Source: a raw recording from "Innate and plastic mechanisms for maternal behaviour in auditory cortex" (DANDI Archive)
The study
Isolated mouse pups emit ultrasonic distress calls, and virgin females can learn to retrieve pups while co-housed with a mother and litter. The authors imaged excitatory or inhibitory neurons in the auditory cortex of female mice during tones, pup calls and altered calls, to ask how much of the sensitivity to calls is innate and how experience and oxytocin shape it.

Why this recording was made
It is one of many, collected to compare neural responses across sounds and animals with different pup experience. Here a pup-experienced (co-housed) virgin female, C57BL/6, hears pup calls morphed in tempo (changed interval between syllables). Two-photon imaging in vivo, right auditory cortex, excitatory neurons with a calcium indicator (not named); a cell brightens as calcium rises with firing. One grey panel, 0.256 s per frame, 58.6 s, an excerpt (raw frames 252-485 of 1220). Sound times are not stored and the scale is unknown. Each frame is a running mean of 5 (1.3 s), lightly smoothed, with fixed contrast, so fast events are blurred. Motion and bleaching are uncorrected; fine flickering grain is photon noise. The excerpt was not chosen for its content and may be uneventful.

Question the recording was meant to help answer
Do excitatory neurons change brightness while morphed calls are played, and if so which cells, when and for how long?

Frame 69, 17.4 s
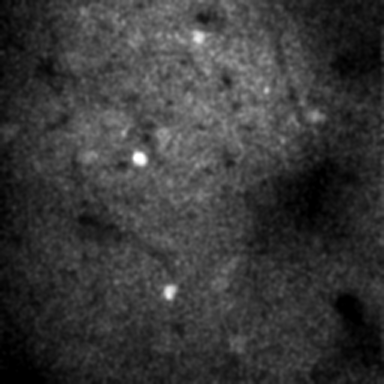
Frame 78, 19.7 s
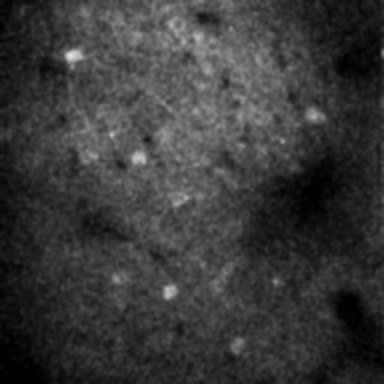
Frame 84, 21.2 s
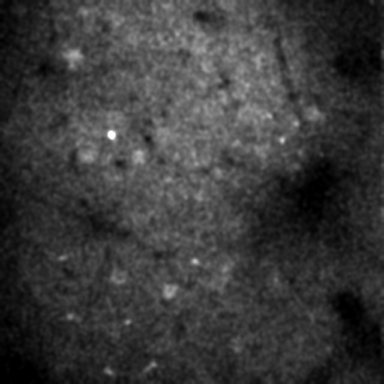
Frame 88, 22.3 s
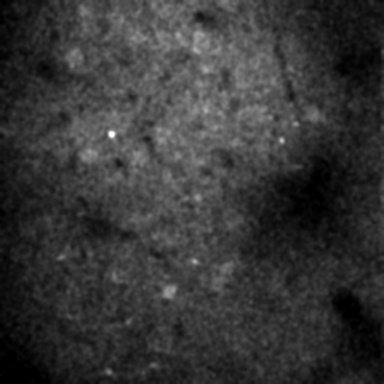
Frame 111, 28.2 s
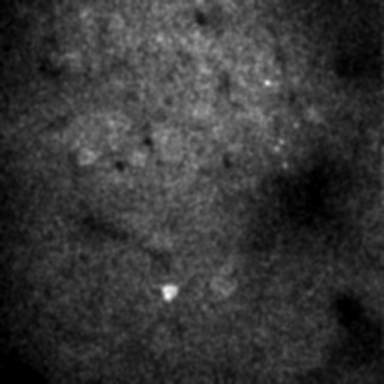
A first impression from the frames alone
A spot that looks like part of the upper-left neuron's process lights up later without its soma. Seen: near 20-22 s the upper-left soma is bright with a faint process just below it. At 33.3 s a bright punctum appears at nearly the same place as that process while the soma is not visible. Near 36.6 s another punctum flares on the opposite flank, again with a quiet soma. The notes mention only the second. Established: dendrites can have local calcium events without somatic spiking. Inference: these could be branch-restricted events in this neuron's dendrites, at two sites and two times. Boutons of other neurons passing by are an equal alternative.

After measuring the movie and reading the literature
Bright dots beside a neuron, firing without it
Two tiny dots beside a brain cell in a mouse's hearing cortex do light up while the cell is dark, and one of them, followed in two recordings, flares and rests largely independently of the cell, so it probably belongs to another neuron, although this could not be proved without tracing the wiring.

No available test can show which cell the spots belong to: that needs a structural stack. What follows is one soma and two spots in one mouse.

The flares are real. After registration, one spot peaks at 33.3 s and another at 37.1 s, rising 105 and 160 grey levels while the soma stays at baseline. The detector finds 64 bright and no dark events of this size in the movie. The first spot lies exactly on the stub that leaves the soma at 20 s; the second touches no visible process. The reader's description is accurate.

Does the first spot behave like part of the cell? A second recording of the same field helps. Across both, the spot fires 13 times, and in 11 the soma stays below +20. The soma rises 7 times; the spot peaks with it in 3, which is what chance gives in each movie. Twice it is clearly missing: +6 where 41 was predicted, and -2 where 31 was predicted, against noise of about 8. Nothing is detected along the process during the spot's events. The second spot fired once in the first recording and never in the second, so little can be said of it.

Several measurements go against my reading. In the main movie the correlation with the soma, 0.43, just exceeds its null limit of 0.41, because both lit at 20 s. Neither spot has a correlated partner elsewhere, as sister boutons of an axon might, although the same method does find partners for a known trio. The process is also not detected at the two soma events that lack the spot, so weak spread from the soma could explain the silence. The soma was slightly raised at three of the spot's events in the second recording.

Seen: a persistent spot whose activity is largely independent of the adjacent soma. Inferred: that it belongs to another neuron (single bouton or cross-cut neurite), about 62%. A spine or stub of this cell is about 27%; a branch spike about 7%, as neither flare is seen to spread.

Could processing make this? The single optical plane can: structures at slightly different depth overlap, so exact overlap does not prove continuity. The 1.3 s running mean could merge separate spot and soma events at 20 s, but cannot create a flare without the soma. The excerpts, about 59 s each, limit the counts.

The source paper could not be opened; its abstract concerns cell responses to call timing. The nearest paper opened, PMC6821494, already describes rare local dendritic and single-spine events with a quiet soma, and PMC6974354 warns that other cells' neurites mimic them. Nothing general is left as new. Without sound times, no link to pup calls can be tested.

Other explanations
(a) P1 is a spine or stub of this neuron with synapse-local calcium; about 27%. For: exact overlap, joint f81 event, no partner boutons, single-spine events known in layer 2/3 (PMC6821494). Against: coincidence with the soma only at chance (3 of 7), silence at f93 and f142.
(b) Branch-restricted dendritic spike, the reader's reading; about 7%. Against: round spots of about 2 px sigma, no detected spread, P2 on no visible branch. The spread test is weak, because the process reaches only z 2.6 even in the largest soma event.
(c) Noise, motion or focus artefact; about 1%. Against: multi-frame, registered, no negative events in main, same site active in a second recording. Other movies had 0-8 negative events, most in rec_15980486 (8 against 89 positive).
(d) Glia, autofluorescence or other; about 3%. Not tested directly.
Link to sounds: untestable, no sound times.

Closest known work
Nearest: PMC6821494 (opened in passages): in motor cortex most dendritic transients coincide with global events, independent ones are rare, and single-spine ones are shown in layer 2/3. Same: small spots active with a quiet soma. Differs: the tree was resolved, so membership was known. What is left as new: nothing general; only an unassigned example in auditory cortex.
PMC6974354 (opened in passages): about 3% of tuft transients branch-specific in V1 layer 5; warns that neurites of other cells, and spines above a dendrite in small regions, mimic local signals.
PMC6664352 (opened in passages): review; boutons brighten with presynaptic spikes, and apparent branch-specific events need the trunk signal.
PMC5792425 (opened in passages): V1 boutons imaged structurally, calcium in cells; only loosely related.

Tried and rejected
Partner-bouton maps for P1 and P2: negative, with a working positive control. Soma-seeded map to trace the dendrite: a few remote cells sharing the 20 s event, top r 0.70 within the null maximum of 0.71. The first correlations used an 8 px high-pass, which biases points near the soma negative (most of the ring -0.13 to -0.45, one +0.10), so neuropil-subtracted traces replaced them: soma-P1 r 0.43 in main (null -0.25 to 0.41, just above it, carried mainly by f81) and 0.10 in rec_15980495 (null -0.31 to 0.32). Clustering of puncta at somata: 3 seen, null mean 1.2, 95% 0-4; approximate soma list. Not attempted: decay kinetics (5-frame running mean) and physical size (no scale).

